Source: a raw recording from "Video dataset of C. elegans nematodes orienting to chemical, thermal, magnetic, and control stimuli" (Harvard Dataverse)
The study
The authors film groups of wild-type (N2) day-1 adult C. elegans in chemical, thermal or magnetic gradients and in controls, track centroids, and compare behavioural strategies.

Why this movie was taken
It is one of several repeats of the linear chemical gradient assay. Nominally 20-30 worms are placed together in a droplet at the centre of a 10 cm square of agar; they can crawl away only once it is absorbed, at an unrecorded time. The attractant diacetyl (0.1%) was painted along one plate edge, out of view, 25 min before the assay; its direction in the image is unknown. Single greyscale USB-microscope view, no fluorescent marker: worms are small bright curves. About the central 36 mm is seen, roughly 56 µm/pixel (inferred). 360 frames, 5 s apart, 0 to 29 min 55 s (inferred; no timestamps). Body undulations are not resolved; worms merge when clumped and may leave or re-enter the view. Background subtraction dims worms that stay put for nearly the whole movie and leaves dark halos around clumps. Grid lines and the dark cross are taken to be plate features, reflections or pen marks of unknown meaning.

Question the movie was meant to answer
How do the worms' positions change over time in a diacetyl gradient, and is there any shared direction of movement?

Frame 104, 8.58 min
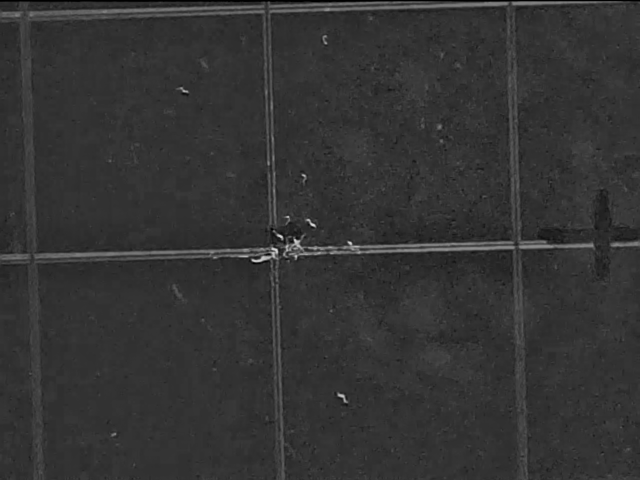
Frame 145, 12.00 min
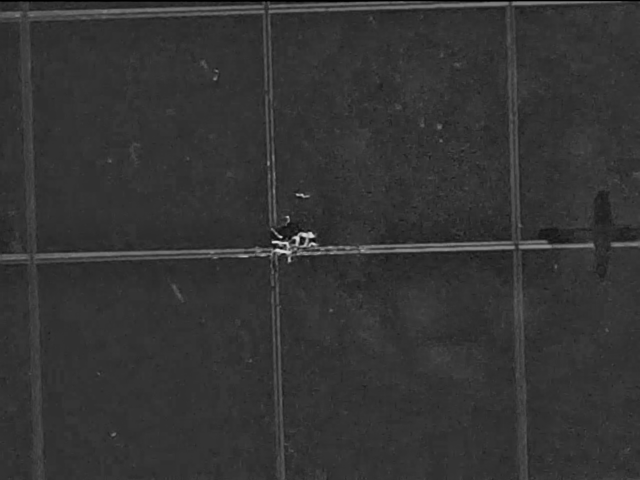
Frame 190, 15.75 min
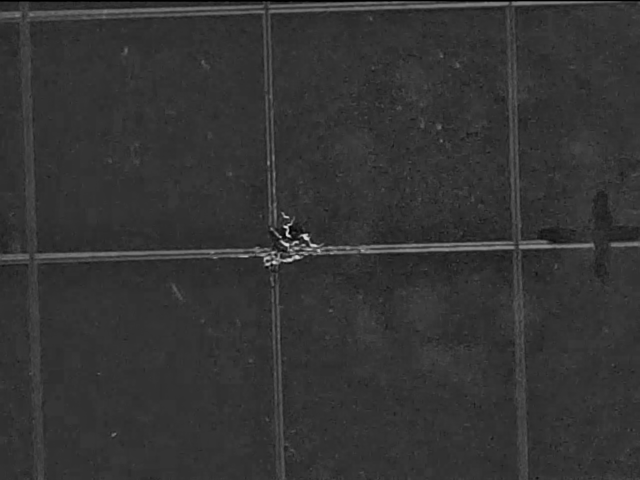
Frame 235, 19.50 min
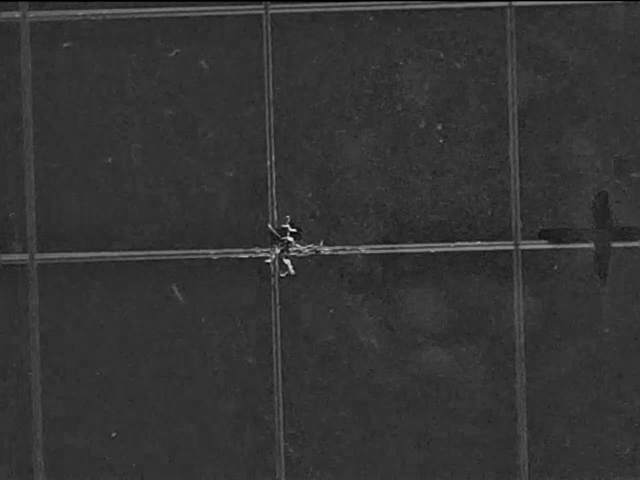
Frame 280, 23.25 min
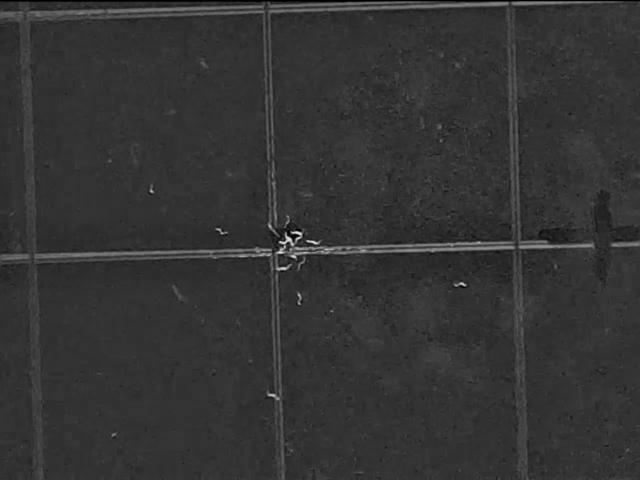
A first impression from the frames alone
One quadrant holds a free worm almost continuously from about 7.7 min, although momentary headings look scattered. Seen in the contact sheets: from 7.67 min to the end, nearly every sampled frame has at least one small, changing body roaming or dwelling in this quadrant. The quadrants toward the cross are mostly crossed in episodes (about 3.4-10, 17-18, 22-25.6 and 28-29.9 min). This quadrant is not the largest one in view, because the release point sits off-centre away from the cross. The notes followed instantaneous headings and ended on a weak lean toward the cross, so time-integrated residency points elsewhere. Inference: worms that linger and turn there could be accumulating by a turn-rate or speed bias without ever sharing a heading, which is how biased random-walk chemotaxis can look. One or two long-lived roamers could also produce the pattern, and fixed faint marks in this quadrant could be miscounted as worms.

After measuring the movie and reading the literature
Two roaming worms keep one quadrant occupied
One quarter of the view does hold a roaming worm almost all the time from about 7.7 minutes, but nearly all of that time belongs to what look like just two worms, one after the other, so this one movie cannot show that worms were drawn to that side.

The test this claim most needs, residency aligned to the odour edge across repeats, cannot be run, because the edge direction is unrecorded. What follows concerns one movie and essentially two animals.

The observation is right. From frame 93 the upper-left quadrant holds a free worm in 88-97% of frames, depending on masking, against about 15%, 33% and 48% in the others. Fixed marks drop out with the median image. Groove shadows inflated the last 27 frames of the loosest count. The maximum projection and the sampled contact sheet hide identity and time, which is how two paths could look like a population preference; the counts here come from single frames.

Following individuals, worm A (frames 65-273) and worm B (227-334) give 235 of 268 frames; adding top-edge re-entries gives 250, or 260 with gaps of up to three frames filled. I saw A recross the vertical groove and B arrive while A was still there. A's return at the left edge and B's passages of the top groove are inferred.

Is that more than chance? The quadrant's share of worm-frames is ordinary (p=0.19-0.28, random rotation of excursions). Its near-continuous occupancy is borderline: p=0.086 for two worms, 0.025 if every inferred link is wrong. The quadrant was chosen after looking. One of two no-stimulus controls also has a quadrant occupied in 100% of late frames, though with more free worms.

The proposed turn-rate or speed bias is not supported. Turning is no more frequent there than elsewhere, and the lower pooled speed belongs to A; B is fast in the same place. The three other diacetyl movies lean to image right, 72-84% of detections, but with unknown odour direction that settles little.

Why each worm stayed is untested. Both turned one way, about 11 degrees per 5 s. Removing that bias shortens B's simulated stay (48 to 29 frames) but hardly changes A's (81 to 80), so looping helps explain one of two. Against a purely passive reading, real stays were longer than most shuffles of the same steps, which 5-13% match with bias kept and 1-5% with signs flipped. A local influence of odour or agar is therefore possible.

The preprint was not found. Curved paths and long path memory are published, and a recent assay paper wants more than 100 worms and opposed arenas before quadrant accumulation is interpreted. The residency is real, but two animals are too few to carry a behavioural claim.

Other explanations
1) Odour-driven retention by steering, turning or speed (about 9%). For: stays longer than shuffled paths, occupancy p=0.025-0.086, lower pooled speed. Against: no turn-rate excess, speed difference carried by one worm, share p=0.19-0.28, other diacetyl movies lean to image right. The decisive test, repeats aligned to the painted edge, cannot be run.
2) Local physical cause such as agar texture, worm trails or groove barriers (about 10%). For: same shuffling excess; grooves bound the area. Against: A and B both crossed the vertical groove and turned in open agar. Untested.
3) Static marks or groove shadows miscounted (about 1% as main cause). They inflate frames 333-360, but moving worms are plain.
4) Remainder, including wrong identity links hiding several worms (about 2%).
Against UL as the attractive side: without A and B, other late excursions sit in LR (160 of 262 worm-frames) and LL (85), p=0.009. That was a post hoc removal and is not a finding.

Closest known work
Nearest opened: PMC2982830 (passages read): worm paths on agar are gently curving segments broken by abrupt turns, with long persistence of orientation between turns. Same: smooth curved runs. Differs: shape-based analysis of trajectories, no quadrant residency.
PMC5662291 (passages read): paths approach diffusion only at about 1000 s. Same: positions of one worm stay correlated for many minutes, so frames are not independent. Differs: no quadrant analysis in what I read.
PMC11953739 (passages read): requires more than 100 worms per plate and opposed arena orientations before quadrant accumulation is read as chemotaxis. Same: quadrant counting. Differs: endpoint counts, other odours.
PMC3391229 (passages read): geometry of turns; only loosely related.
PMC6249258, PMC12135928 (search abstracts only, not opened): turn-rate and steering strategies in chemotaxis.
Left as new: nothing beyond the description of two paths in one movie.

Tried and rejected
- My first mechanism, one-handed looping as the reason for both stays, was narrowed: removing turn bias changes B but not A. A toy walk with constant turning favoured it (20% of excursions stay at least 97 frames against 0.2-1.5%), but its parameters were mine.
- Consistent one-way turning: 7 of 14 long tracks here, 0 of 8 in the other diacetyl movies, 5 of 13 in CTRL9 and 5 of 31 in CTRL10. Too few and too fragmented to compare conditions; the 0 of 8 goes against a general looping claim.
- Automatic track 0 and early parts of 1, 2, 3, 22, 23, and all of 36, were static groove detections and were discarded.
- First tracker undercounted CTX10 (0.94 free worms per frame), so movies are compared by detections with static cells removed.
- No identical neighbouring frames; the largest jumps fall mostly at 10-frame intervals, compatible with compression keyframes.

